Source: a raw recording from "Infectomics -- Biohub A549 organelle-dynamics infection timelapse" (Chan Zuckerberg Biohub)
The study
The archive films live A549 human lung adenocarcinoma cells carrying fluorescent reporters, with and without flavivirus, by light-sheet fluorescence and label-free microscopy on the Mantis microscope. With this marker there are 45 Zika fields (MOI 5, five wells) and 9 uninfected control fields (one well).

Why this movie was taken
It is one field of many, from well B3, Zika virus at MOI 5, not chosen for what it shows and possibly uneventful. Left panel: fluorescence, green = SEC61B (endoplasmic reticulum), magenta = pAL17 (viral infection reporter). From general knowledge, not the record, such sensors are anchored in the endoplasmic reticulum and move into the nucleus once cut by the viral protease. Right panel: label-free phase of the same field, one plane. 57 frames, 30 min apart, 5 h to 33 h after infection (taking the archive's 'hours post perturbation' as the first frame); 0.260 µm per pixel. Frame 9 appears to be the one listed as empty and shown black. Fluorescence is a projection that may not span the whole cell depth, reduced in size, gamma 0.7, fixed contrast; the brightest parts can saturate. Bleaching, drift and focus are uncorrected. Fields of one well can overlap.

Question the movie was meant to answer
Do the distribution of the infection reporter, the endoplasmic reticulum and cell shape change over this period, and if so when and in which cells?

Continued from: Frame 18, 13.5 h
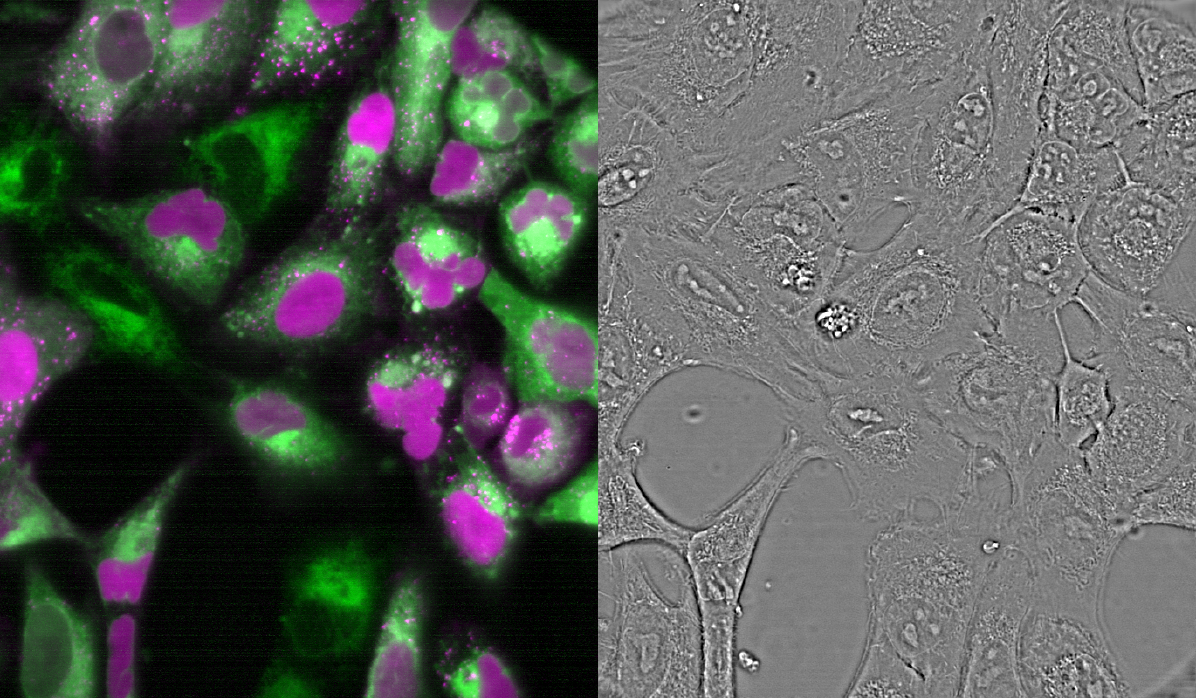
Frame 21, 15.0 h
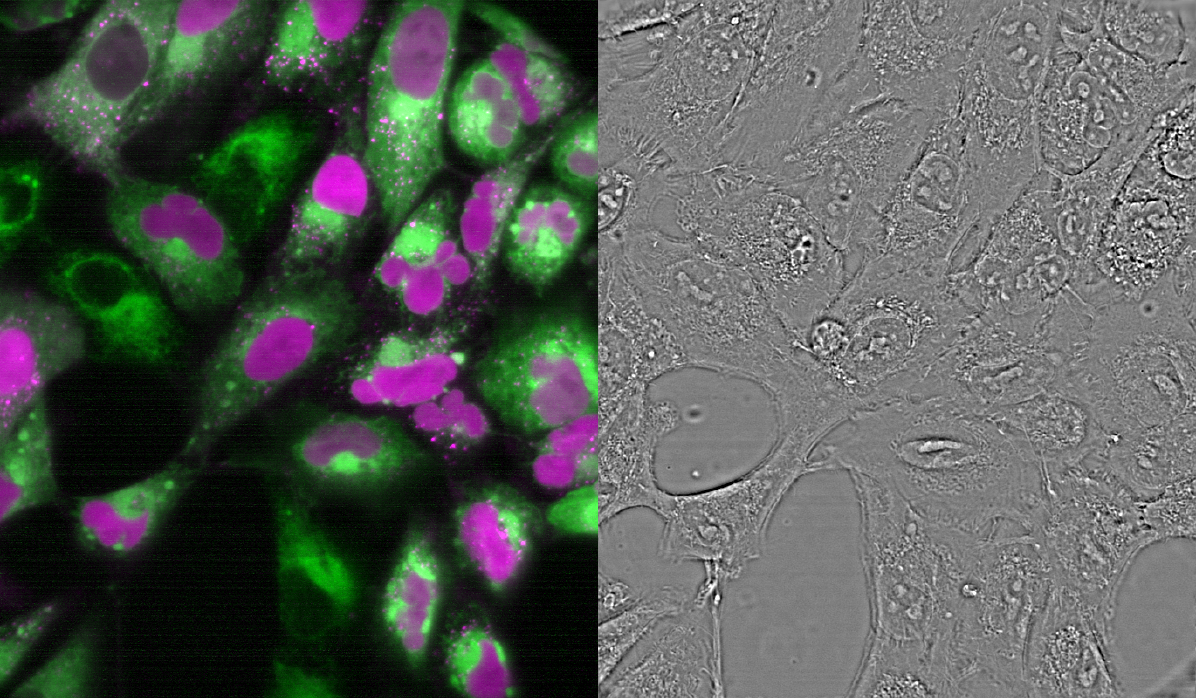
Nuclear deformation is spreading to newly divided cells. At the lower right, both daughters had reloaded their nuclei by 14 h, matching the earlier import pattern. By 15 h the smaller daughter's nucleus had split into a cluster of lobes and its sister's was also lobed. At the lower left, the earlier daughters drew apart until a thin thread trailed from the upper one, whose nucleus then became lobed. Lobing soon after mitosis could reflect uneven nuclear reassembly or respreading forces, so it is weaker evidence for Zika than I implied.

The partner's petals have separated further around a persistent SEC61B mass, suggesting sustained indentation near the centrosome. The bulge below it has been reabsorbed into an elongated nucleus, so that deformation was reversible. ER has broken into bright clumps in the upper-right lobed cell and gathered around a narrowed nucleus at the bottom; viral remodelling is possible, but compaction would look similar.

Nuclear reporter no longer rises, yet the surrounding ER still dims in it, taking several non-dividing nuclei to about 2 to 3 times their perinuclear ER. Most of the anchored reporter in those cells has therefore probably been released.

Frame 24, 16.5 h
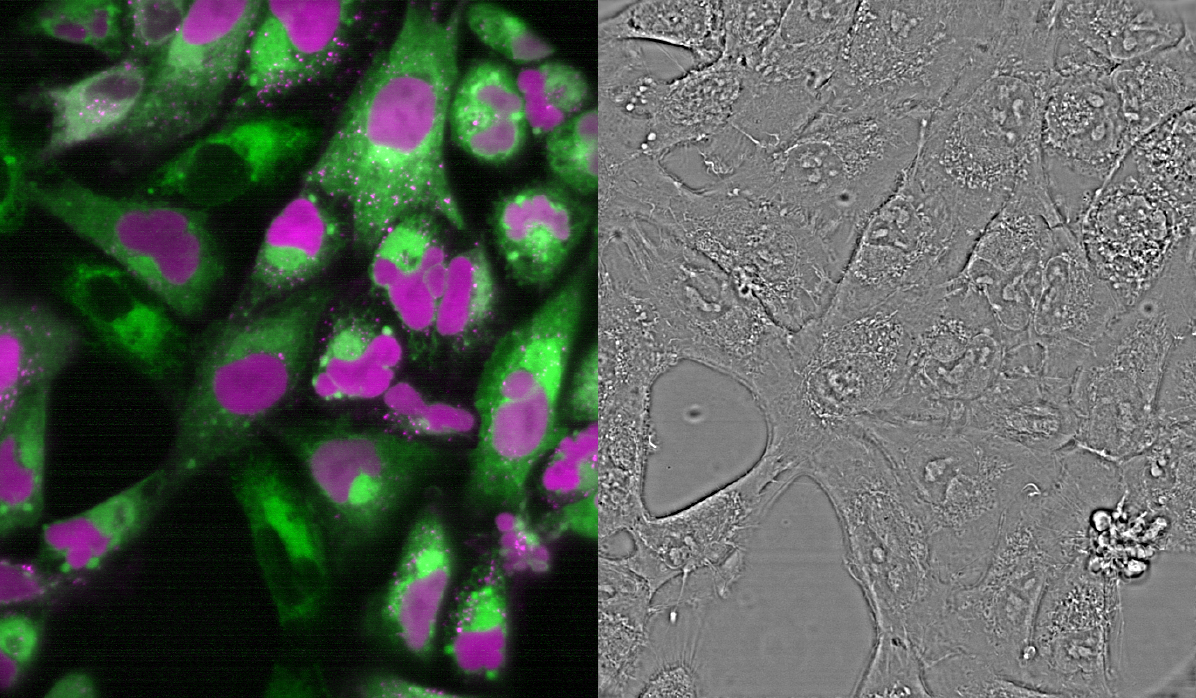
A cell at the lower right dies within about an hour, the first clear death here. At 15.5 h its nucleus is intact; by 16 h it is shrunken and blebbing, and by 16.5 h it has broken into refractile bodies, with fragmented reporter and little SEC61B left. This fits apoptosis, in which caspases dismantle nucleus and cytoskeleton. The cell had moved its reporter into the nucleus mainly between 7.5 and 10.5 h, so it was probably infected and died some six hours later; one death could still be background.

At the upper left, a pale-nucleus cell rounds on retraction fibres at 16 h and has probably divided by 16.5 h, leaving two pale-nucleus cells, so proliferation continues alongside death, and division again does not load the reporter.

Below the lobed cluster, one cell's SEC61B mass has become rounder and presses into a now kidney-shaped nucleus, as a growing viral membrane compartment or a centrosome-centred ER cluster might. The partner's ER mass has opened a dark centre, perhaps a vacuole or excluded organelle. The small lobed nucleus nearby has stretched into an elongated shape, so its lobing is partly reversible. Tracked surviving nuclei now hold about 2 to 3.5 times the reporter of their perinuclear ER, even in the initially pale kidney-nucleus cell, so the shift from ER to nucleus is well advanced.

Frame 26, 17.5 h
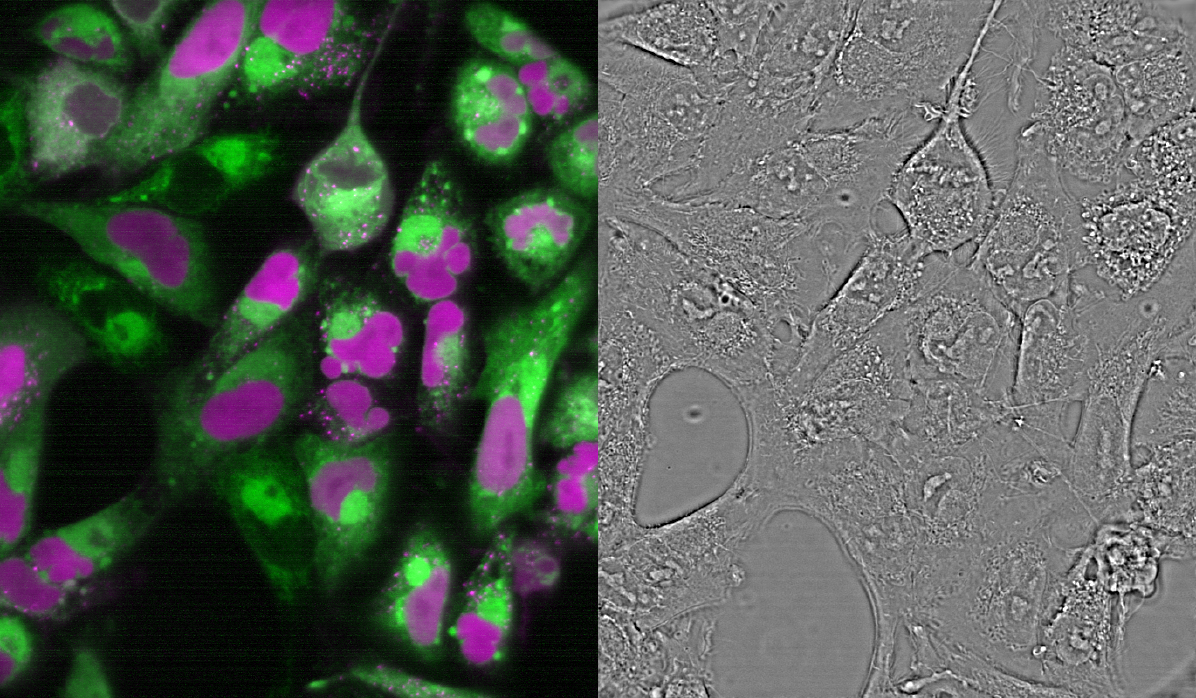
A third phase of cell behaviour is under way: one cell enters mitosis while ER compaction appears in more cells. The large cell above the lobed partner draws in its lower edge by 17 h with its nucleus still intact, then by 17.5 h becomes a teardrop on one taut process. Its reporter has left the nucleus for the cytoplasm, and a dark, ragged zone excludes both reporter and SEC61B, probably condensed chromosomes and spindle after envelope breakdown. Collapse before death could look similar, but there is no blebbing.

In two cells that carry almost no reporter, SEC61B has gathered into a compact mass around a darker centre, like the partner's. Their empty nuclei cannot say whether protease is active, because there is no sensor to cut. In other work, Zika concentrates ER into perinuclear replication compartments even without microtubules or actin (PMC10754076), so replication membranes are a good candidate, though ER surrounding an excluded centrosome-Golgi region could look alike.

Nuclear shape remains plastic: the right-hand cell's bud has merged into an elongated nucleus, while the small stretched nucleus has become lobed again. The dead cell's remnants have lost most reporter.

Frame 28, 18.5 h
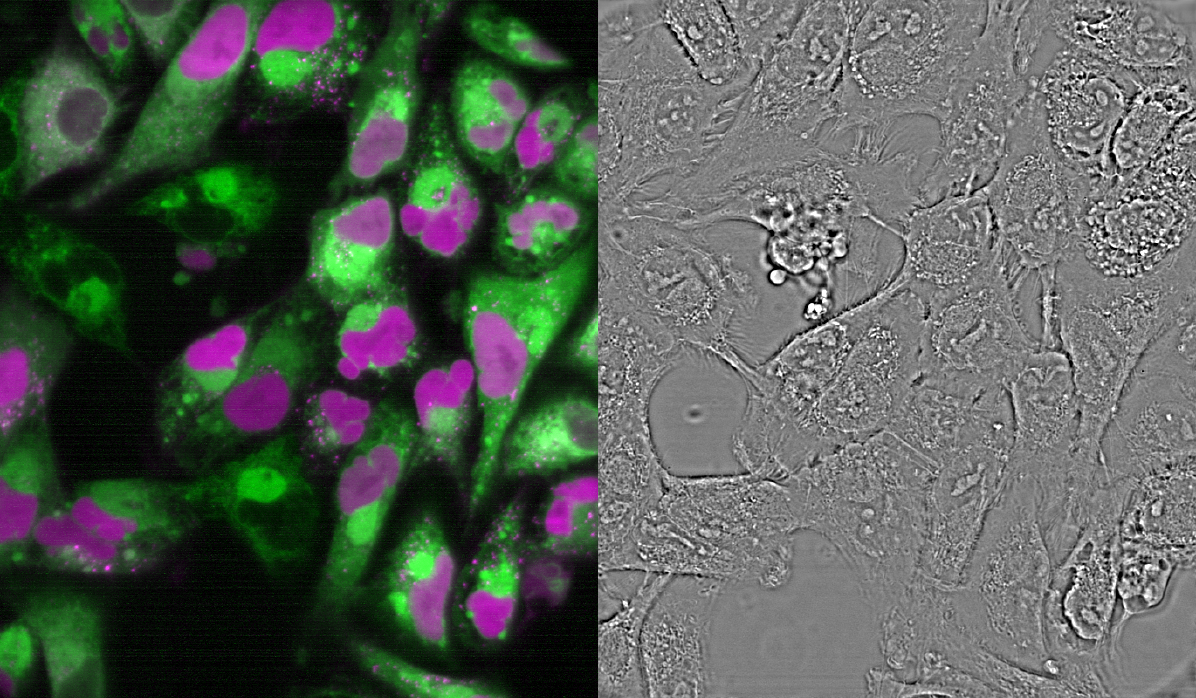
Division and death now occur side by side. The teardrop cell was in mitosis: by 18 h it had split into two cells whose small nuclear areas still excluded reporter, and by 18.5 h both nuclei had refilled. This import within about 30 minutes matches earlier daughters and needs no new protease cleavage.

To their left, a broad, flat cell with a smooth nucleus is still intact at 18 h, then is replaced by a blebbing, refractile cluster at 18.5 h, with only small reporter and SEC61B fragments left and a cell-free space around it. This second death fits apoptosis, and Zika is a likely cause. It is the former gap-side cell, which had a compact ER body and a repeatedly lobed nucleus earlier and had since moved nearly all its reporter from ER to nucleus. Its ER body had thinned and its nucleus smoothed by about 16.5 h, so these features preceded death but did not have to persist until it.

The kidney-shaped nucleus has lengthened and largely lost its dent as its ER mass shifted behind it, so the indentation depends on where the mass sits. The lobed partner keeps its ER mass with a dark centre.

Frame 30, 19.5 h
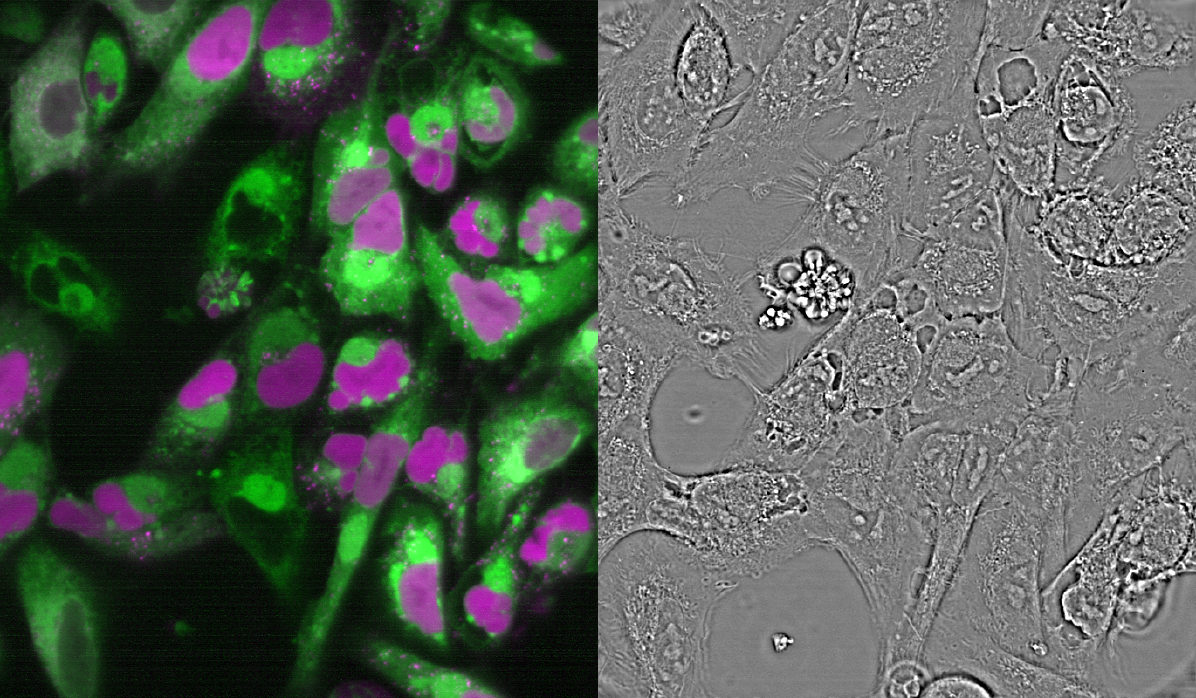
The most telling change is a set of smooth, phase-clear compartments appearing beside the most lobed cells. Small bubbles fringe several cells of the upper-right column at 19 h. By 19.5 h at least one much larger compartment, faintly bordered by SEC61B, lies beside the ring-ER cell (the lobed partner, with SEC61B around a dark centre), and its right-hand neighbour shows clear crescents between its ER-wrapped nucleus and an outer SEC61B rim. In other work, Zika can drive ER-derived vacuolation before a paraptosis-like death (reviewed in PMC6971992), making this a candidate viral effect. However, fluid-filled gaps between retracting cells could look similar, especially for those lower in the column.

The ring-ER cell's nuclear petals have separated into rounded lobes around its persistent ER ring, while the lobed cell below gains bright SEC61B clumps around its nucleus. Sustained ER compaction and nuclear deformation therefore coincide in cells whose reporter is already mostly nuclear.

The second dead cell has condensed into a cluster of bodies still holding ER and some reporter, supporting apoptosis, and a pale-nucleus neighbour has moved up beside it. At the right, a broad cell has retracted its long tail and respread, which looks like ordinary migration.

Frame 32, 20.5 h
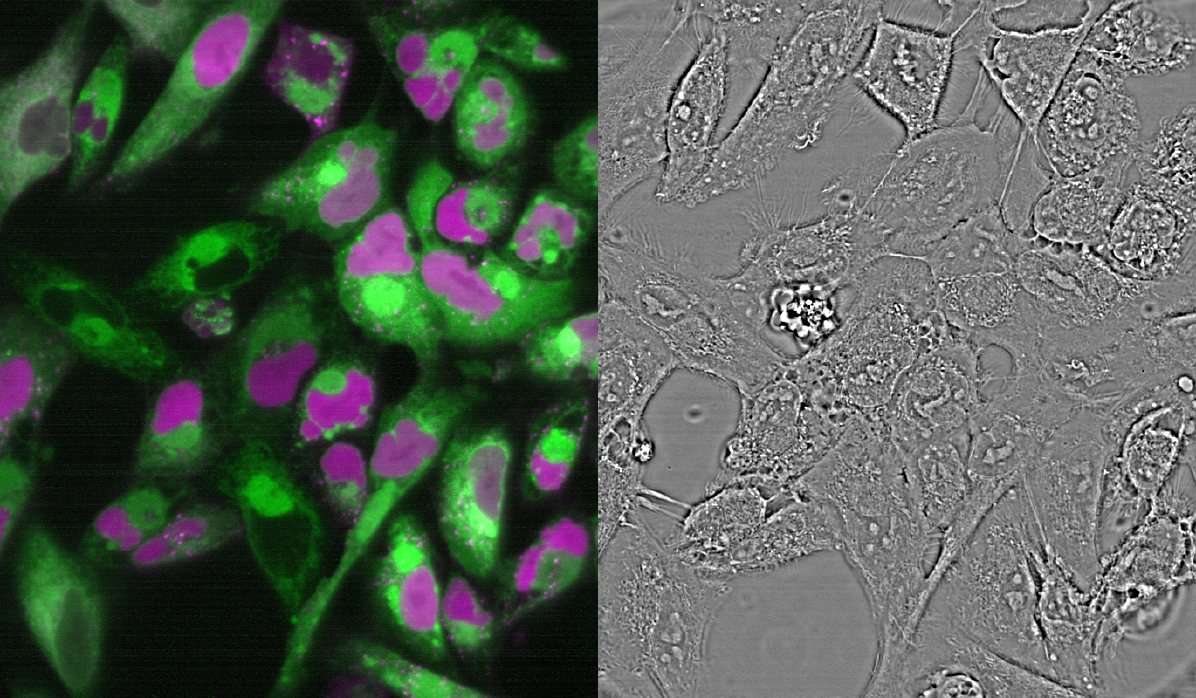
The clear compartments that I raised as possible viral vacuoles now look more like spaces between moving cells, which weakens the case for Zika vacuolation. The largest, beside the ring-ER cell, widens by 20 h, and by 20.5 h a retracted, sharp-edged cell on taut processes borders open space there; those lower in the column have mostly closed as cells respread.

At the top, a reporter-rich cell is probably entering mitosis. Its nucleus is full at 19.5 h, but by 20 h reporter has spread through the cytoplasm, and by 20.5 h the cell has contracted on retraction fibres. Early death is less likely without blebbing, though chromosomes are not clearly resolved.

Two neighbours in mid-column have gathered SEC61B into rounder, sharper bodies beside dented nuclei, and the cell above them has gained nuclear lobes. One body covers about 100 µm², within the 50 to 300 µm² reported for Zika main replication compartments (PMC10754076); centrosome-centred clustering remains possible. In most reporter-positive cells of the column the nucleus is already the brightest reporter compartment and the ER holds little, so the absence of further nuclear gain means the shift is largely complete there, not that cleavage is absent.

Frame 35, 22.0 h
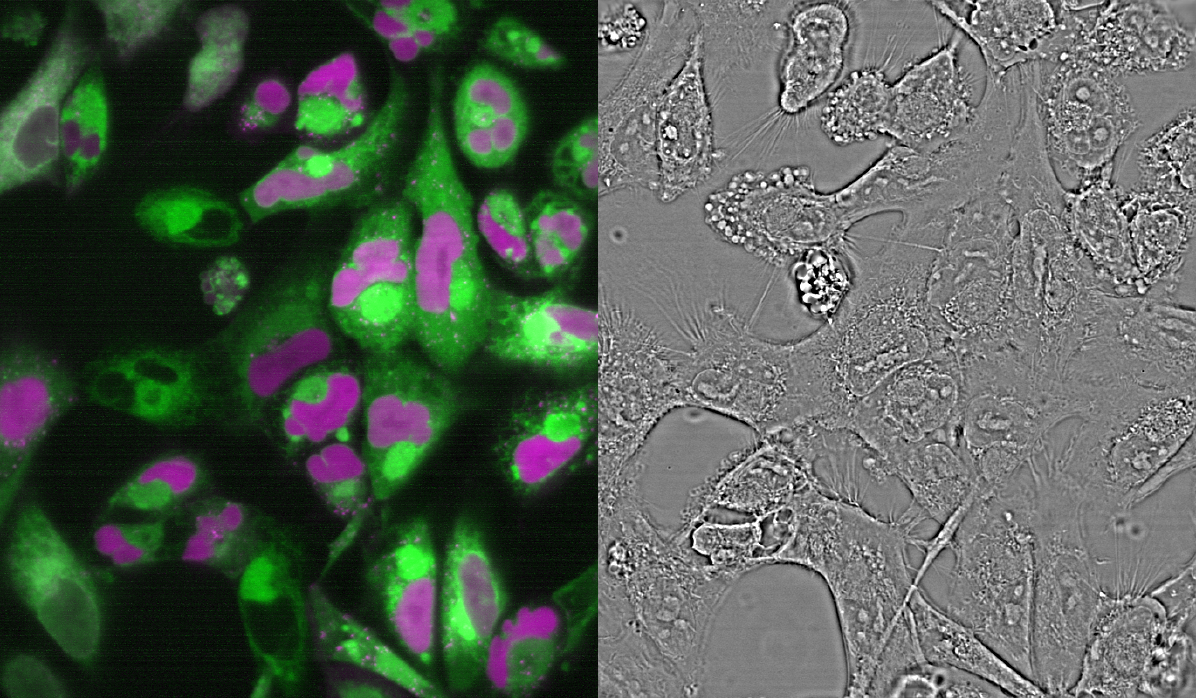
Mitosis has proceeded in the contracted reporter-rich cell at the top: by 21.5 h two joined cells occupy its place, and by 22 h both nuclei have refilled. One daughter is smaller and holds much less SEC61B, so the ER was probably shared unequally.

In the elongated cell to its left, the nucleus loses most reporter by 21 h, before the cell shortens onto retraction fibres with no clear nuclear outline. Mitotic entry is possible, but nuclear-envelope rupture before death could look similar. By 21.5 h, the pale-nucleus cell above the second corpse has a crowd of round bubbles along its free edge. These may be blebs marking early injury or retraction, since its nucleus remains intact.

In mid-column, a stretched cell breaks from its long tail, leaving an ER-containing strand, while the ER behind its lobed nucleus shortens into a compact body. This cell already held a compact ER mass before it stretched, so retraction has reshaped that mass rather than created it. The broad cells at the upper and lower left keep less reporter in the nucleus than in their diffuse ER, showing no sign of cleavage, which makes them an internal contrast to the column's reporter-filled nuclei.

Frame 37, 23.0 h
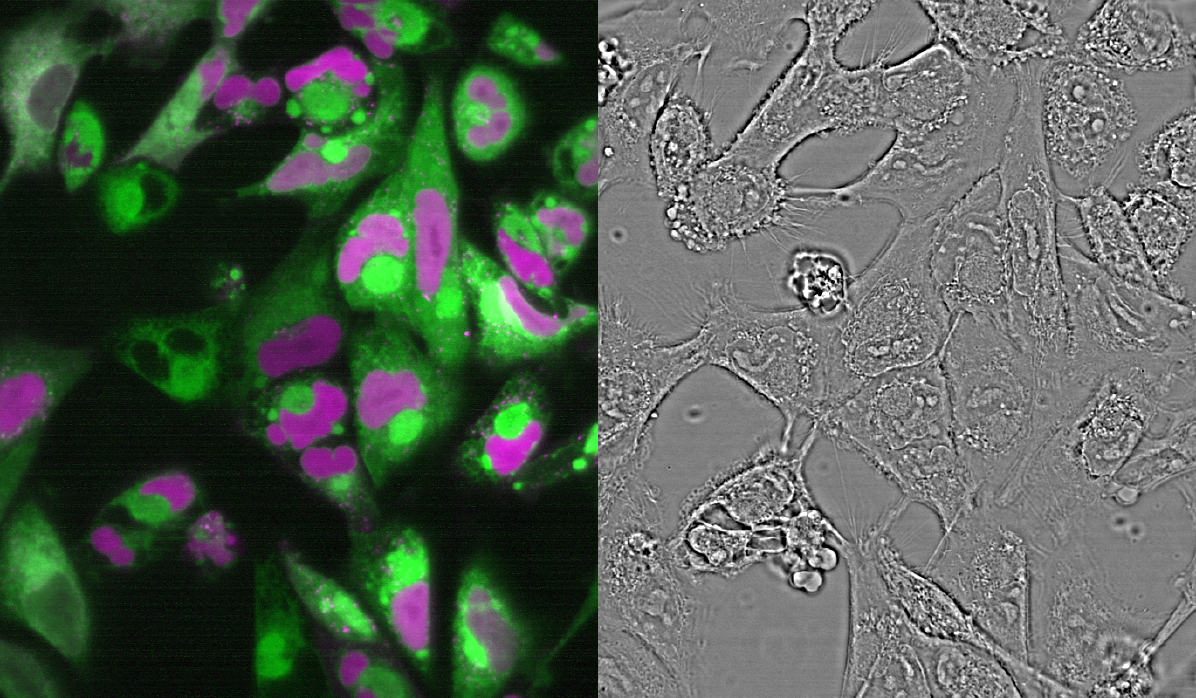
A third cell is dying, and its nucleus was already lobed. In the lower-left trio, the right-hand cell's nuclear lobes are still distinct at 22.5 h; by 23 h they have broken into a small cluster, SEC61B has faded and smooth blebs bulge from the cell. This fits apoptosis. The second cell to die had also been lobed, but earlier, and many lobed cells survive, so lobing does not set the time of death.

The upper-left cell that lost nuclear reporter was probably in mitosis, not rupturing: two cells now lie there, each with a reporter-filled nucleus. The bubbles on the pale-nucleus cell have receded as it moved away with its nucleus intact, favouring reversible blebbing.

Both daughters at the top now have lobed nuclei, the ER-rich one curving around its SEC61B mass, so early post-mitotic deformation recurs. At the right, one nucleus has bent into a crescent, and a contracting neighbour shows lacy ER around small dark spaces, possibly vacuoles. Reporter remains mostly nuclear in the deformed and dividing cells, whereas the broad pale-nucleus cell at the upper left still keeps it in the ER.

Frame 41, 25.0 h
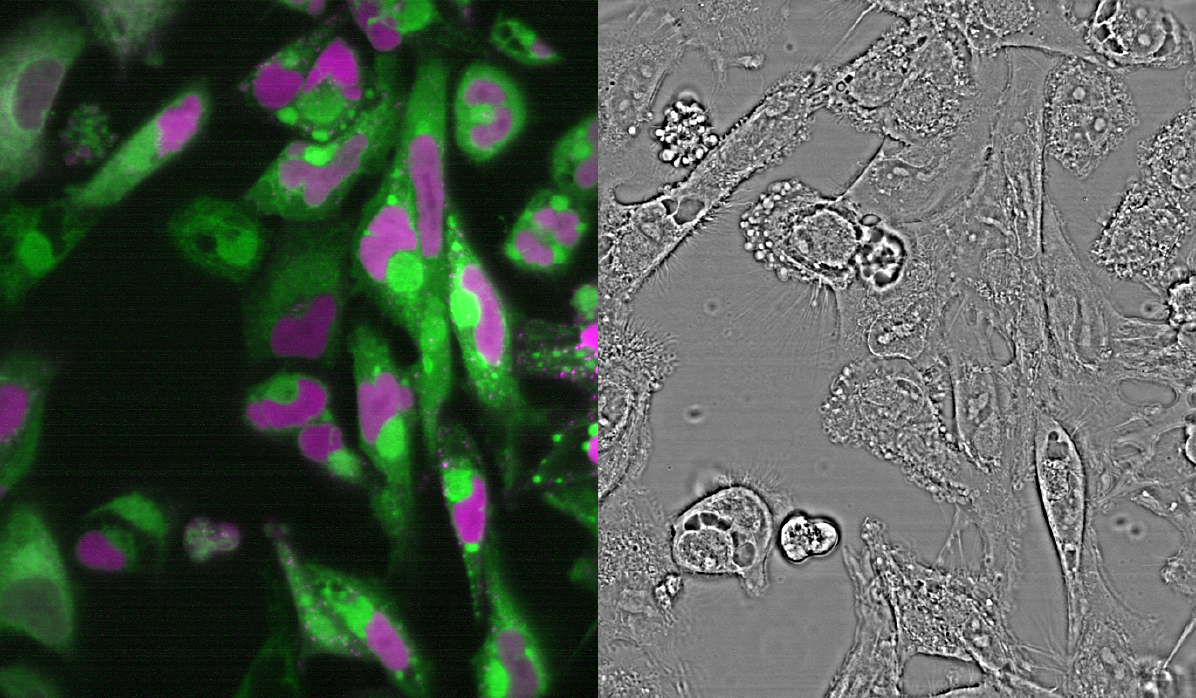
Cell loss is accelerating among cells whose remaining reporter is mainly nuclear. At the upper left, a small cell with dense ER and weak, uneven reporter confined to its nucleus rounds up by 23.5 h and is a cluster of refractile bodies by 24 h, a fourth death that fits apoptosis. In the lower-left trio, the dying cell collapses into compact bodies. The upper survivor's nucleus loses its reporter between 24 and 24.5 h while SEC61B persists, fitting nuclear-envelope rupture or mitotic entry. In phase it now seems to wrap around its neighbour, perhaps a cell-in-cell arrangement, though overlap could mimic this.

Beside the second corpse, a pale-nucleus cell withdraws its long processes and gathers bubbles at its edge, its nucleus intact, so reversible blebbing remains possible.

Nuclei stay plastic: the cell that used to lie just below the lobed partner has drawn its nuclear lobes into a kidney shape around its ER mass, and the crescent nucleus has straightened beside a compact SEC61B body. The upper-left daughters have separated.

